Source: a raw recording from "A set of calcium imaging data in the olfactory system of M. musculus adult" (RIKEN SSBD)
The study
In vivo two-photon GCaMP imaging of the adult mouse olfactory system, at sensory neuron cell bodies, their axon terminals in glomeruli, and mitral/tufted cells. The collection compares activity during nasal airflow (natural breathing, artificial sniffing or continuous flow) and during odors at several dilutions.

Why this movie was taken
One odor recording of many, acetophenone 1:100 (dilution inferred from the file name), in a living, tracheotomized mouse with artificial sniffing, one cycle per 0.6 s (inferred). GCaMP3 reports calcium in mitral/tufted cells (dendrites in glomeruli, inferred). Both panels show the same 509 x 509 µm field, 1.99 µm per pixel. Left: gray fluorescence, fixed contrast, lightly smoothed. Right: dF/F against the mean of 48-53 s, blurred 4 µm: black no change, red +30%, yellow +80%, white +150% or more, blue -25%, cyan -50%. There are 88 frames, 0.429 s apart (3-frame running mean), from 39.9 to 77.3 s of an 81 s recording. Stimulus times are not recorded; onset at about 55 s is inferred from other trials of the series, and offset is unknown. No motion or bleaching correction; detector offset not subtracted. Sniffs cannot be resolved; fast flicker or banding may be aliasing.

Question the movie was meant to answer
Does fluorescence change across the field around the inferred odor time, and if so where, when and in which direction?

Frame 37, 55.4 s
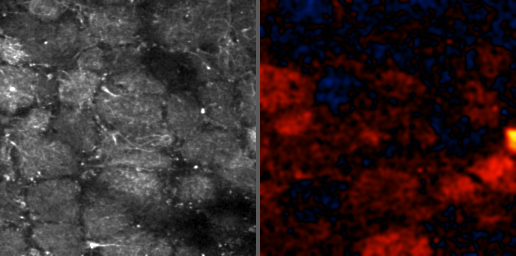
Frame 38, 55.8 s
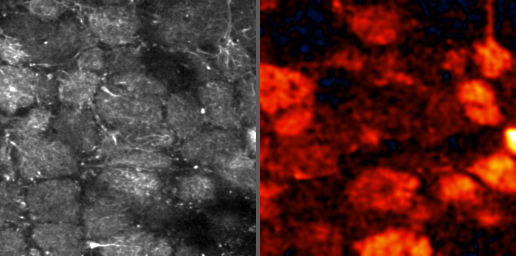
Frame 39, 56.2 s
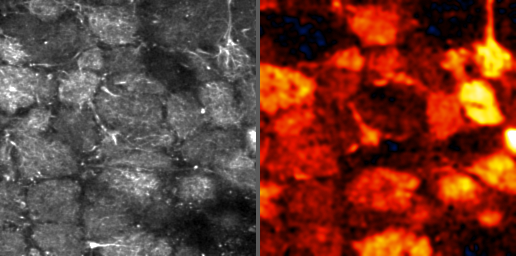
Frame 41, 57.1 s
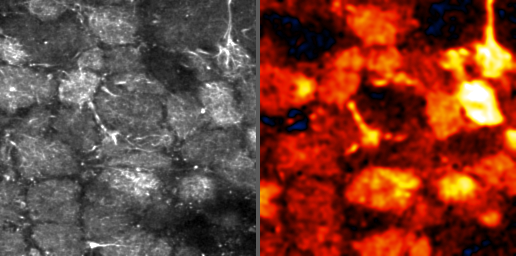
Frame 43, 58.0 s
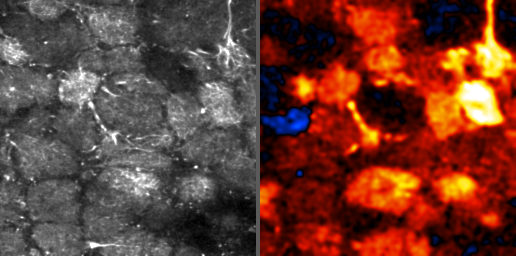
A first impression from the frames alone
Early odor-excited glomeruli reverse into suppression while later recruits stay excited. Seen: these glomeruli brighten at 55.4-56.2 s, then pass below reference while the excitation elsewhere continues. The small left one goes from about +35% to about -25% in roughly 3 s. Glomeruli recruited a frame or more later (two-lobed, its neighbour, upper-right tuft) hold for about 10 s. Known: decay of a calcium rise only returns to rest, so an undershoot means ongoing activity was cut. Inference: receptors that respond fastest may adapt, block or desensitise below their airflow-driven level, or early strong input may recruit local inhibition. The bottom-centre glomerulus is an exception, early but sustained, so latency alone does not set the later sign.

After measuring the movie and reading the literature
Some odor-lit glomeruli dim below rest within seconds
During an odor lasting about 12 seconds, 4 of 23 measured regions of a mouse's smell center brighten and then dim below their starting level while 12 others stay bright, in both trials of one field; the idea that they dim because they switched on first did not hold up.

What failed or could not be tested comes first. The rule that early glomeruli reverse did not survive an unbiased onset measure in the replicate, and the cause of the reversal cannot be tested here: there are no sensory-terminal, odor-free or no-airflow recordings.

What is seen is a clear change of sign. Of 23 excited regions, 4 reverse in both trials: small left, outer left-edge, large left and lower right-edge. In the main trial they peak at +35 to +100% and settle at -14 to -36% while the odor response continues in 12 others. Two further regions reverse in only one trial. The field does not move, texture in the dimmed glomeruli survives and a quiet region does not fade. Three reference windows give the same answer. Averaging three frames can blur onset but cannot make a pure decay go negative. It does, with 0.43 s frames, limit any claim about order.

On order, half-peak time favors the rule (rho 0.49 and 0.26 by block; about 0.48 and 0.49 by region). But a response cut short reaches half its peak sooner: simulated responses with the same start differ by 0.9-1.8 frames. Fixed-threshold onset gives -0.02 and then -0.39, the wrong sign. In trial 2 four sustained regions precede every reverser that crosses the threshold, and only 2% of the earliest blocks are later suppressed. Controlling row and peak brings back positive values, 0.54 and 0.21, and some sustained regions are truly later in the main trial, so a weak tendency stays open. Sniff phase relative to the scan probably explains why order changes between trials (inference).

The suppression outlasts the odor. All four regions are still down at 69-72 s in both trials; two stay down to the end, large left rebounds in both, and lower right-edge rebounds in one. This fits slow recovery from a loss of drive better than inhibition by neighbours that have already gone quiet, but slow inhibition is not excluded (inference). Five of 12 sustained regions also undershoot after offset in both trials; seven do not meet that criterion.

The nearest paper opened, PMC8059884, reports biphasic glomeruli in 3.5% of pairs and finds suppressed output usually paired with suppressed input. The source paper was not readable and may show this trial. What remains is a repeatable example, in one field of one animal, of a known response type, with the proposed rule unsupported.

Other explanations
1. Inhibition inside the bulb, local or lateral: about 33%. For: sustained neighbours stay active throughout; PMC11908152 argues for interglomerular inhibition. Against: all four stay suppressed at 69-72 s after the neighbours' excitation has ended, though slow inhibition or slow calcium recovery could do this; PMC8059884 found little evidence for it.
2. Depolarisation block of axons or output cells: about 10%. For: fast collapse. Against: the two-lobed region peaks at +199/+208% and still averages +150%; different cells may differ, so not excluded.
3. Motion, focus, bleaching or processing: under 3%.
4. The latency rule as a weak real tendency: about 15%. Supported by half-peak and the peak-controlled partials; opposed by threshold order in trial 2 and by early regions that do not reverse (bottom-centre, +43/+42%; right-edge spot, +5/-5%). Blocks are not independent, and peak control is itself affected by truncation.

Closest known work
Nearest opened: PMC8059884 (passages read). Same: excitation then suppression in one glomerulus during odor (biphasic glutamate in 26 of 748 pairs, 3.5%), and adapting or sustained neighbours. Differs: glutamate imaging, odors of 2-4 s. What is left: the particular case of acetophenone for about 12 s, with suppression outlasting the odor; no new principle.
PMC8474650 (passages read): 62 of 500 mitral/tufted glomerular measurements complex, 18 changing polarity across repeated pulses.
PMC11908152 (passages read): inhibition linked to higher sensitivity, across concentration and not time.
PMC4219419 (passages read): tufted cells adapt fast to 15 s odors, mitral cells vary.
PMC7335155 (passages read): inhibitory responses detected in sensory-neuron glomeruli; topic is mixtures.
PMC4585128 (opened, only the header came back; abstract): habituation after 30 s odor reflects reduced peripheral input.
PMC6397951 (not opened, abstract): glomerulus-specific onset latencies.

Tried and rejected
As causes of the reversal: drift or focus, bleaching, saturation or repeated frames, choice of reference window (three windows agree within 4 points for the four regions), 3-frame averaging (cannot make an undershoot, by arithmetic). Raster timing affects latency (onset against row, rho -0.18 to -0.56) but does not explain the half-peak relation. Loss of an airflow-driven signal: inconclusive. Literature searches for a latency-to-later-suppression rule: none found.
Corrected from my first version: simulated half-peak bias is 0.9-1.8 frames, not 0.9-1.4; the lower right-edge rebound did not repeat; 'many' sustained glomeruli undershooting is 5 of 12 in both trials.

